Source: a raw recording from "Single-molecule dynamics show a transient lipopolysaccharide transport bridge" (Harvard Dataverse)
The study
The authors film single dye-labelled subunits (LptA, B, C, D or E) of the machine that carries LPS from the inner to the outer membrane of bacteria (inferred to be live Escherichia coli), under several conditions.

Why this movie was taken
It is one of many recordings in the collection; those at 0.5-1.3 s per frame were made for spot lifetimes. Grey spots are labelled LptB, the cytoplasmic ATPase of the inner-membrane complex (subunit inferred from strain numbers; tag and dye unknown). The cells carry an arabinose-inducible LptC-LptA fusion; this is the control without arabinose. No stimulus is recorded. TIRF lights only the cell side next to the coverslip; cell outlines are not shown. Single panel, 150 frames 0.50 s apart, 0 to 74.8 s, the start of a 200 s recording. A spot-rich 30.7 µm square was cropped and enlarged to 0.080 µm per pixel, lightly smoothed and background-subtracted, with fixed contrast; the brightest objects saturate. Bleaching and drift are uncorrected. Spots can vanish by bleaching, blinking or leaving the lit zone; some may be dye stuck to the glass. Brightness and spot counts cannot be compared between movies.

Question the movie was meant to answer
How long do single LptB spots last, and how do they behave, without induction of the fusion?

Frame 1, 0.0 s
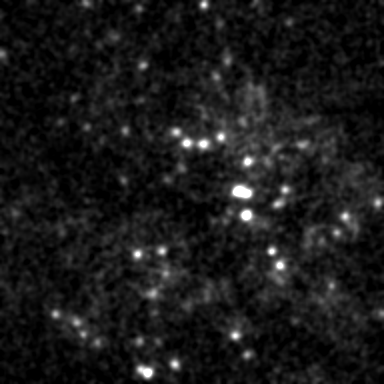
LptB is the ATPase that powers LPS export. In other work, two LptB subunits sit on the cytoplasmic face of LptF and LptG, and their ATP-driven cycle pulls LPS out of the inner membrane and pushes it through LptC onto a periplasmic LptA bridge, which leads to LptD-LptE in the outer membrane. A complex anchored to both membranes should barely move, whereas an unbridged one should diffuse in the inner membrane. Spot lifetime and motion may therefore report how long LptB stays in a held complex, here without induction of the LptC-LptA fusion, though bleaching can also end a spot.

At the start, several dozen labelled LptB spots are visible, many compact and round, as expected for molecules that move little during an exposure. Some lie in short rows about 4 µm long, probably several complexes along one or two cells, although no outlines confirm this. Fainter haze between them could be faster LptB, molecules deeper in the cell or autofluorescence. The brightest, elongated object probably contains at least two unresolved emitters, and it or others could be dye on the glass. One frame cannot yet separate bridged from free complexes, or give any lifetime.

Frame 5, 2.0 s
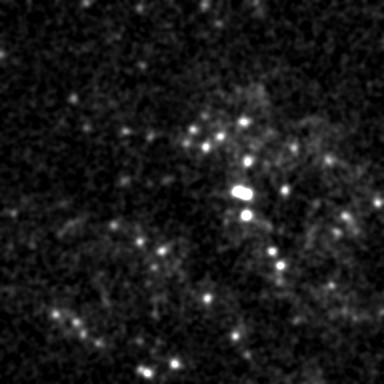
LptB now separates into molecules that hold still and molecules that come and go within a second or so. The lower-left row, the pair below and beside the central bright object, and several isolated spots keep their positions for 2 s, as expected for LptB in complexes anchored to both membranes, though dye on the glass would look the same.

Other LptB spots turn over. One beside the central object is mostly lost by 0.5 s, while another appears below it at 0.5 s and a third above it at 1.5 s, both staying put afterwards. Bleaching cannot create spots, so these arrivals are probably diffusing LptB being captured, or dyes leaving a dark state. In the upper row, one spot nearly disappears at 1.0 s and returns almost in place, blurred and then compact, which fits blinking, brief mobility or replacement. At lower left, a spot lost by 1.5 s is followed by one about 1 µm away at 2.0 s, possibly the same molecule released and re-held.

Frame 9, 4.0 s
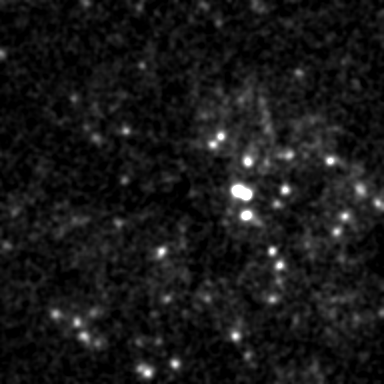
LptB continues to divide into held and short-lived molecules, and one spot now shows an intermediate behaviour. In the cluster above the central object, an LptB spot blurs at 2.5 s, sharpens at 3.5 s and ends about 0.6 µm nearer a neighbour that has not moved, so this is not stage drift. It probably loosened, slid within the inner membrane and was re-held, though replacement by another molecule is possible.

Other stops are brief: two held spots, one left of the central object and one below right, each gain a close companion for a single frame. Around them, the cluster's brightest member is gone by 3.0 s, and an isolated spot below fades in place by 4.0 s, where release and bleaching look alike. A new spot below the lower-right pair lasts from 3.0 to 4.0 s.

A thin, curved haze roughly 4 µm long above the cluster suggests mobile LptB along a cell edge. The persistent rows and pairs still favour some stable complexes without induction.

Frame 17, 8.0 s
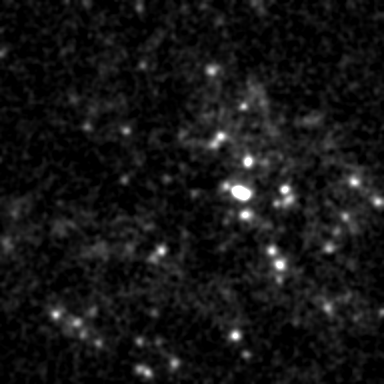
LptB now shows what may be a capture: a mobile molecule near the pair just right of the central object appears as a streak at 4.5 s and is already compact at 5.0 s, about 1 µm from the nearest held spot. It dims and blurs at 5.5 s, then by 6.0 s is compact again about 0.5 µm nearer that spot. It stays beside the pair to 8.0 s with small shifts, apart from vanishing for one frame at 7.5 s. It is therefore probably held loosely and in steps rather than fully immobilised, although blinking could cause the gap.

Release and bleaching still cannot be told apart. A bright held spot farther right is steady to 6.0 s, faint at 6.5 s and gone by 7.0 s; this abrupt loss suits a single molecule. The spot below the lower-right pair, still bright at 5.0 s, is lost by 5.5 s. Near the right-hand pair, a third spot shifts about 0.6 µm between 6.5 and 8.0 s, suggesting slow sliding or replacement.

One member of the upper pair nearly vanishes at 6.0 s and returns almost in place by 6.5 s, favouring blinking or rapid re-holding. The lower-left row and central pair persist, so some LptB remains held for at least 8 s without induction, if these are not dye on the glass.

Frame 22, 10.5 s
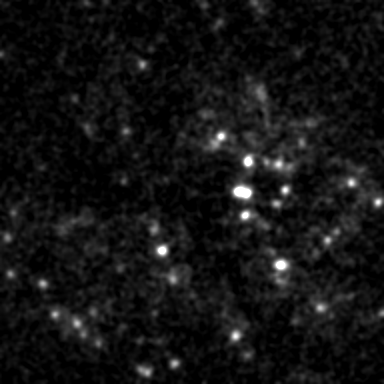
LptB's captures look reversible. The molecule that settled beside the pair right of the central object at 6.0 s becomes compact at 8.5 s, then fades and blurs from 9.0 s and is gone by 10.5 s, while its two neighbours stay. A stay of about 4 s, ending in blur, favours slipping free within the inner membrane over simple bleaching, though a dimming dye could look similar.

Other LptB is lost more abruptly: the upper member of the lower-right pair holds position through 10.0 s and is absent at 10.5 s, where release or bleaching would fit. By contrast, the isolated topmost bright spot is only a visitor. It appears at 8.0 s, shifts about 0.4 µm and is gone by 9.5 s, so it is probably LptB pausing for about a second.

The companion left of the central object shifts against it, then disappears by 9.5 s as that object again shows the two lobes it had at the start; whether the companion joined it cannot be told. In the cluster above, the weaker pair member nearly vanishes at 9.0 s and returns in place at 9.5 s, again suggesting blinking or rapid re-holding. The lower-left row persists, extending apparent holding there beyond 10 s.

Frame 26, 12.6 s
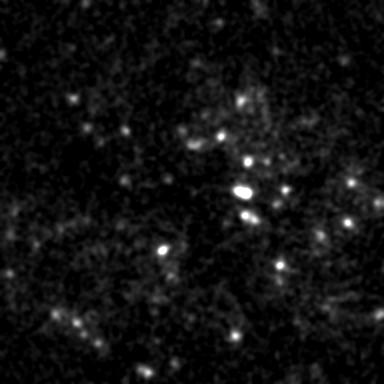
LptB molecules keep switching between moving and being held, and one new arrival can be caught in the act. Just below the central object, an LptB spot is compact at 12.6 s about 0.8 µm from a held one. The haze beside that held spot, clear from 10.5 to 11.5 s, has lain there since the first seconds, so it is probably the body of a cell with diffuse signal rather than this molecule slowing down. The compact spot is then LptB pausing on that cell, but it has been sharp for only one frame.

Release seems to occur in the cluster above. There a third spot joins the pair at 12.0 s, then by 12.6 s both companions have left the unmoved bright member and a smear lies over 1 µm away, too sudden for stage drift. Higher up, another LptB is blurred at 11.5 s, compact at 12.0 s and softer again at 12.6 s, suggesting a hold of about a second. On the right, a spot appears within one frame at 11.5 s and stays put to 12.6 s just as one about 2.5 µm away is lost, so replacement or dye recovery is likelier than transfer of one molecule.

The lower-left row still persists, so long and brief holds coexist without induction, unless the row is dye on glass.

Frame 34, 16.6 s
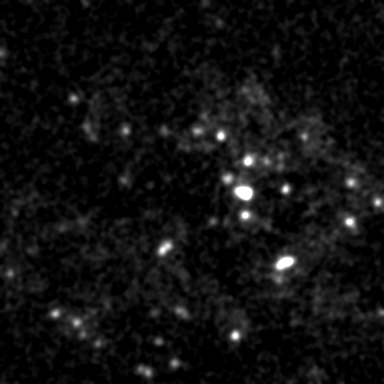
LptB keeps making brief stops around longer-held molecules, and the possible capture below the central object was not lasting. That companion blurs by 13.1 s and is gone by 14.6 s beside an unmoved neighbour, favouring a momentary pause in diffusion. In the cluster above, the smear sharpens into a spot at 13.1 s, fades at 14.1 s and vanishes by 14.6 s, so the mobile LptB there was probably re-held for about a second.

Slower capture is possible above the central object: haze at 14.1 s, a weak spot at 15.1 s, then a brighter spot at 16.1 s that stays to 16.6 s. By 16.6 s the bright spot at lower right has lengthened and the isolated spot left of it has doubled, probably because a second LptB arrived or recovered from a dark state beside each.

The lower-left row persists past 16 s. Recurrent visits near held spots could reflect shared cells or favoured sites, which these data cannot distinguish.

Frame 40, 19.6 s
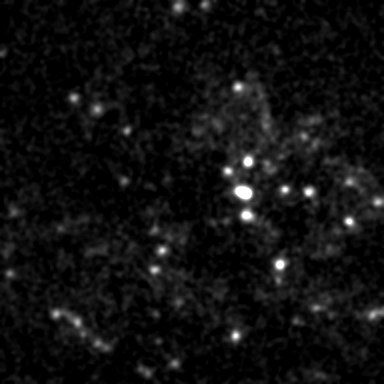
LptB both leaves and enters the held state in this interval. The cluster's bright member, fixed through 18.6 s, appears as a spot about 1 µm away at 19.1 s and is gone by 19.6 s while its neighbours stay put. This suggests release after a hold of several seconds, then diffusion, although bleaching plus a new arrival would look alike.

A capture probably occurs right of the central object, where LptB is faint at 17.6 s and sharpens into a bright spot that stays from 18.6 to 19.6 s. The slow capture suggested above the object did not simply continue: that LptB is lost at 17.1 s and a spot returns at 18.1 s about 0.6 µm away, so re-holding nearby or replacement is likely. Both doubled spots lose their companions by 19.6 s, after intermittent returns, which fits repeated brief pauses or blinking.

The lower-left row now looks almost continuous, perhaps because mobile LptB fills gaps between held molecules. That would favour a shared cell over dye on glass.

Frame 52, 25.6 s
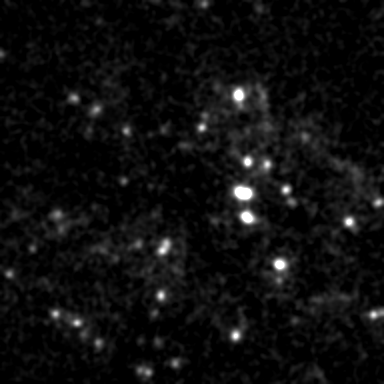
LptB continues to be caught and let go around stable molecules. At the top of the central cluster, the spot present at 19.6 s fades and is gone by 21.1 s. A compact LptB is back within about 0.4 µm at 23.1 s, nearly disappears at 24.1 s, and is bright again from 24.6 to 25.6 s, up to 0.6 µm from the earlier position. These interruptions fit loose, repeated holding or a blinking dye that also moves, rather than one steady capture.

Just above and right of the central object, LptB brightens at 20.6 s, is nearly lost by 22.6 s, then is bright at 24.1 s and compact at 25.1-25.6 s. Repeated stopping there hints at a favoured site or a confined molecule. Below the object, the haze beside the held spot brightens into a streak about 1 µm long for one frame at 21.6 s, as expected if LptB diffuses along that cell. From 24.1 s the held spot has a close neighbour about 0.4 µm away, so a second LptB has probably stopped there.

Losses continue: the cluster's left member goes by 21.1 s, and the outer member of the right-hand pair by 22.6 s, after holding about 5 s, while its neighbour stays; bleaching remains possible for both. The lower-left row has separated again into spots at their old positions, consistent with transient mobile LptB having filled the gaps between molecules apparently held beyond 25 s.

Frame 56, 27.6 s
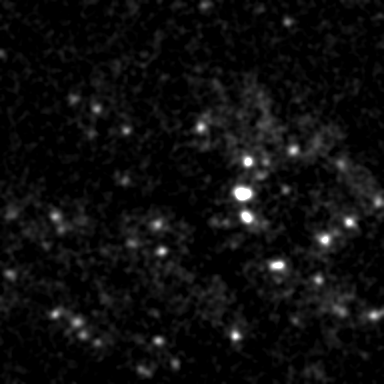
LptB is released or lost at several sites while new molecules stop elsewhere. At the top of the central cluster, the LptB that had returned dims and blurs at 26.1 s and is gone by 27.1 s, so its stop was short. Just above and right of the central object, the newly condensed LptB blurs at 26.6 s and splits into two weak patches by 27.1 s while its bright neighbour stays fixed, suggesting loosening and local sliding, perhaps with a second molecule.

Right of the object, a spot held since the start drops within one frame at 27.1 s to a weaker level and stays there, in place, to 27.6 s. One of two dyes has probably bleached or gone dark. Each transporter contains two LptB subunits, so one complex could carry two dyes, but so could two molecules too close to resolve or dye on the glass. A new compact spot appears toward the lower right at 27.1 s and is still present at 27.6 s, and another shows above the right-hand pair at 27.6 s; these are probably arrests, or dyes recovering. In the upper-left row, a visitor lasts only about a second.

The lower-left row persists beyond 27 s, now with a clearer third member between its older spots, so brief and long holds still coexist without induction.

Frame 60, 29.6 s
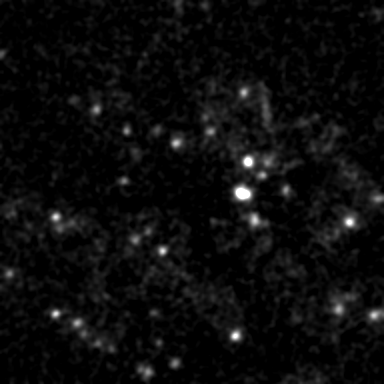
LptB just below the central object changes in a way that looks like one slide but probably involves two molecules. The held spot has had a close, unresolved neighbour since 24.1 s. At 28.1 s both ends of a streak are bright, and by 28.6 s the old position is empty while a compact spot sits about 0.8 µm from it. That is only 0.3-0.4 µm beyond where the neighbour already was. The older LptB was therefore probably released or bleached while the newer one slipped a little, although a single molecule sliding the whole way is not excluded. The survivor stays to 29.1 s, then dims and spreads by 29.6 s.

Other LptB leaves long holds. The bright lower-right spot, held since the start, drops to a faint remnant at 29.1 s and is gone by 29.6 s, when a long-held spot at the far right is also lost; bleaching fits both. The LptB that arrived toward the lower right at 27.1 s vanishes at 29.6 s after only about 2 s. In the cluster above, a held spot dims and shifts slightly at 29.1 s as a bright one appears about 2 µm away. Both show in the same frame, so these are two molecules rather than one fast hop.

The lower-left row still persists past 29 s.

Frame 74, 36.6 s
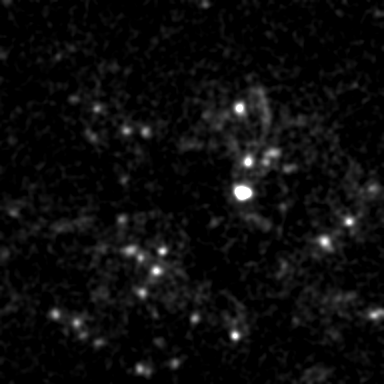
LptB concentrates its brief stops in one patch left of and below the central object, around a molecule that never moves. Two bright spots beside that held LptB at 30.6 s merge into a blur by 32.1 s, become weak patches at 33.1 s and are nearly gone at 34.1 s; new spots gather there by 36.6 s. Bleaching alone cannot refill the patch, so mobile LptB is probably being caught and released within one or a few cells, with blinking possibly contributing.

The LptB left below the central object at 28.6 s was not securely held: it blurs at 30.6 s and is gone by 32.1 s. What remains is the faint streak that has lain there from the start, more likely the body of a cell than one diffusing molecule. The curved haze above the cluster also keeps its place and rod-like form, as expected of another cell. Right of the central object, the weakened spot loses its remaining signal at 36.1-36.6 s, a second step that suits two dyes at one place.

Near the top, LptB is lost by 30.6 s, and a spot about 1.2 µm away is bright at 35.6 s, dims for one frame and is bright again at 36.6 s, more likely a new arrest than recovery in place. The spot above the central object and the lower-left row hold throughout.

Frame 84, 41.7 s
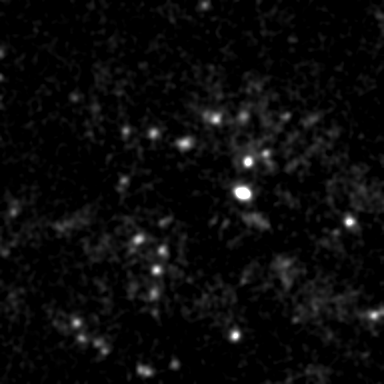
LptB now occupies two sites in the cluster above the central object. A lower spot appears at 37.1 s about 2.6 µm from the upper one while that is still held. The upper site nearly empties at 37.7 s, both show at 38.2 s, the upper dominates at 39.2 s, the lower at 40.2-40.7 s, and neither remains as bright by 41.7 s. Seeing both together means separate molecules, each blinking or stopping briefly. One complex would also struggle to cover that distance in half a second, because E. coli inner-membrane proteins diffuse at roughly 0.1-0.4 µm² per second in other work (PMC4276291).

In the patch left of and below the central object, visiting LptB keeps changing around two unmoved molecules, supporting repeated capture. At lower right, one pair member flickers between bright and dim from 36.6 s, wandering about 0.4 µm, and is lost by 39.7 s. Held spots scatter far less than that, so loose holding ending in release fits better than bleaching of a fixed dye. The lower-left row loses its end member by 38.2 s but keeps others past 41 s, so even this long-held group is not permanent.

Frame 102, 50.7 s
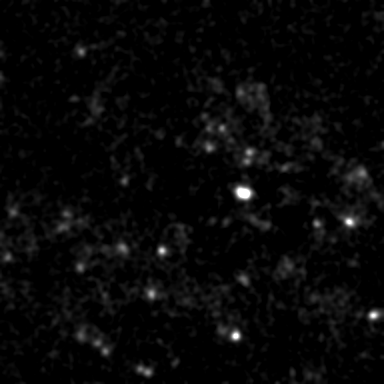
LptB pauses repeatedly at one place above the central object, beside a long-held molecule. A second LptB sits about 1.8 µm from it at 43.2 s, 1.3-1.5 µm at 43.7-44.2 s, is elongated against it by 44.7 s, and forms a compact neighbour about 1 µm away at 46.2 s. It is largely lost at 47.7 s, and a weaker spot occupies the same site from 48.2 to 50.7 s. The stepwise positions suggest approach, brief holding and re-holding, though replacement or blinking could contribute.

The held partner, steady through 48.7 s, dims in place within a second to a weak remnant by 49.7 s, favouring dye loss or blinking over sliding away. In the patch left of and below the object, one of the two unmoved LptB molecules is lost after 49.2 s while the other stays. It had appeared abruptly at 36.6 s, so it held for about 13 s; release and bleaching remain open.

The lower-left row loses a bright member in one step at 43.7 s and thins to two clear members and a hazy remnant, consistent with continued bleaching or release. Those two, and several isolated spots, remain apparently held past 50 s.

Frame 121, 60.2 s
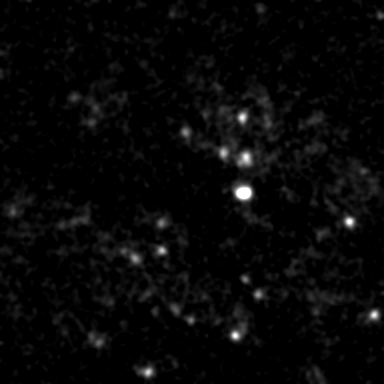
LptB repeatedly returns to one small region in the cluster above the central object. A spot is bright there from 51.7 to 54.7 s and gone at 55.2 s, flashes back at 56.2 s, and is bright again from 58.2 to 60.2 s. Its position is not fixed: it ranges over about 0.6 µm, with a scatter several times that of the long-held spots. A single anchored dye that blinks would not wander like this, so LptB is probably loosely held there, or caught several times, with blinking perhaps adding gaps.

The close pair nearer the central object becomes a brighter, elongated signal within one frame at 52.7 s, so dye recovery or a new LptB arrival is likelier than permanent loss of the whole group.

A brief stop is seen beside the steady right-hand LptB. Its earlier companion is lost by 51.2 s; another appears about 0.8 µm from that position at 54.2 s, holds still through 56.7 s and is gone by 57.7 s. A spot then shows near the first position at 58.2 s and dissolves into haze, so separate short visits fit best.

The lower-left row shrinks to one blurred patch, consistent with further bleaching or release. Several isolated LptB spots hold past 60 s, though dye on glass remains possible.

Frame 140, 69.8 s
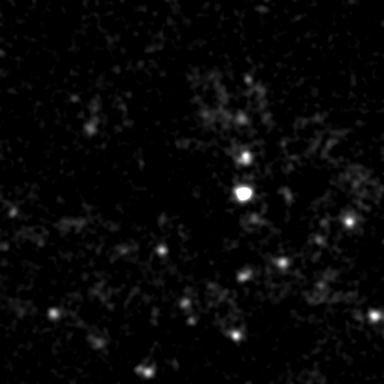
LptB keeps making short, repeated stops around a few molecules that hold throughout. Below and right of the central object, LptB is sharp at 62.8 s, weak at 63.3 s, sharp at 65.3 s, missing at 66.8 s, back at 67.8-68.3 s and again at 69.8 s, with these positions spread over about 0.9 µm. That wandering is far larger than the scatter of the fixed spots and fits loose, repeated holding in a small membrane area, or successive visitors, better than one blinking, anchored molecule.

The recurring site above the central object behaves alike. LptB there is weak at 60.7-62.2 s, bright at 62.8 and 64.8 s, lost by 65.3 s, bright at 68.3-68.8 s and dim by 69.8 s, and its position shifts by up to about 0.6 µm between returns. Repeated capture or sliding along one cell therefore fits better than blinking at a fixed point.

Nearer the object, a molecule left of the close pair is lost as another appears about 1.4 µm away at 63.3 s, leaving by 66.8 s; sliding or replacement would fit.

The molecule left of and below the object has now outlasted all its neighbours, and several isolated spots hold to nearly 70 s, so long holding persists without induction, if these are not dye on glass.

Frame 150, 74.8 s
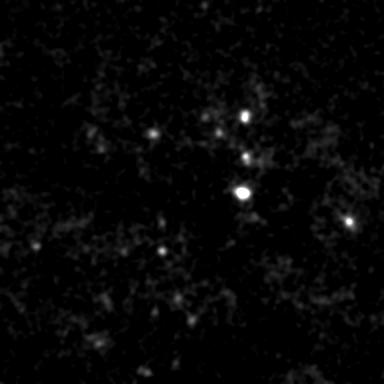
LptB loses several of its isolated molecules over these 5 s, while brief visits continue. The far-right spot is gone by 70.8 s and the one low in the field by 73.3 s; such abrupt losses suit single dyes, but release, bleaching or loss of stuck dye all fit.

Loosening is better supported below and right of the central object. LptB there stretches and shifts about 1 µm at 70.8 s, weakens, then shows as a faint spot slightly farther on at 72.3 and 73.3 s before dissolving into haze. Beside the close pair, another LptB stops about 1.7 µm away from 72.3 to 73.8 s.

The recurring site above flashes for one frame at 71.3 s, is empty at 72.3-73.3 s, then is bright at 74.3-74.8 s, about 0.5 µm from the 71.3 s position. That offset again argues for loose or repeated holding rather than one fixed, blinking dye.

The molecule left of and below the object and the right-hand one remain held. Without induction, LptB therefore shows second-long stops alongside apparent holds of tens of seconds, the latter being lower limits on holding if bleaching ends them.

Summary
LptB is the ATPase that drives LPS out of the inner membrane. In other work it acts as a dimer with LptF and LptG, passing LPS through LptC to an LptA bridge that reaches LptD-LptE (PMC9972910). LptB in a bridged complex should be held nearly still, as bridging to the outer membrane does to another inner-membrane protein, TolA (PMC5852019), while unbridged complexes should diffuse.

Here LptB showed both kinds of behaviour from the first seconds. Of 36 bright compact spots at 0 s, 21 were still in place after 10 s, 12 after 30 s and 4 after 70 s, one of them the saturated central object. One left of and below the central object held for all 74.8 s, one low in the field to 72.3 s. Others began during the movie: the right-hand spot appeared in one frame at 11.5 s and stayed to the end. Many stops lasted one to a few seconds; one molecule settled at 5.0-6.0 s and was lost in blur by 10.5 s.

Held LptB thinned overall: the lower-left row had four clear members to 25.6 s but was one blurred patch by 60.2 s. New stops continued to the end, though fewer, so mobile LptB or recovering dyes kept supplying spots.

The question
Partly answered. Without induction, LptB spots lasted from under a second to tens of seconds, and a few persisted for most or all of the 74.8 s shown. Long holds show at 0.0, 25.6, 41.7 and 74.8 s; brief stops and loosening at 4.5-10.5, 23.1-27.1 and 62.8-73.3 s.

Spot lifetime is not binding lifetime. Many long holds end in a single-frame drop, as bleaching or release of one molecule would. Some long-lasting spots lie away from any cell-shaped haze, including the one right of the central object, and are probably dye on glass. Blinking splits holds and replacement lengthens them. Other recordings vary widely (2 of 17 and 10 of 22 spots passing 30 s uninduced, 11 of 32 in one induced), so these counts cannot show what the fusion does. Bridging is inferred from stillness, and only 74.8 of 200 s were seen.

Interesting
1. LptB spots above the central object lay along one line about 3 µm long, probably one cell. They were at its lower end at 1.5-2.5 s, about 2.8 µm away at 17-20 s, and back near the lower end from 45 s, never two at once. This could be one molecule moving in steps with dark gaps, or successive visitors. The late returns (51.7-74.8 s) wandered over about 0.6 µm, so a fixed blinking dye is unlikely. Faster tracking at sparser labelling would test this.

2. LptB below the central object seemed to slide at 28.1-28.6 s, but a second molecule had been beside it since 24.1 s. Loose holding is better supported below and right of the object (62.8-73.3 s). It may be partly assembled complexes; two-colour imaging with LptD, or depletion of LptA or LptC, would test this.

3. Averaged over time, the faint haze forms rods 2-4 µm long that kept their places, so it probably marks the cells, through mobile LptB or autofluorescence. More than nine in ten stops shorter than 3 s fell on the 40% of the field with most haze. I am confident that brief stops are in cells, and less sure for the longest holds. An unlabelled strain and a cell outline stain would settle both.

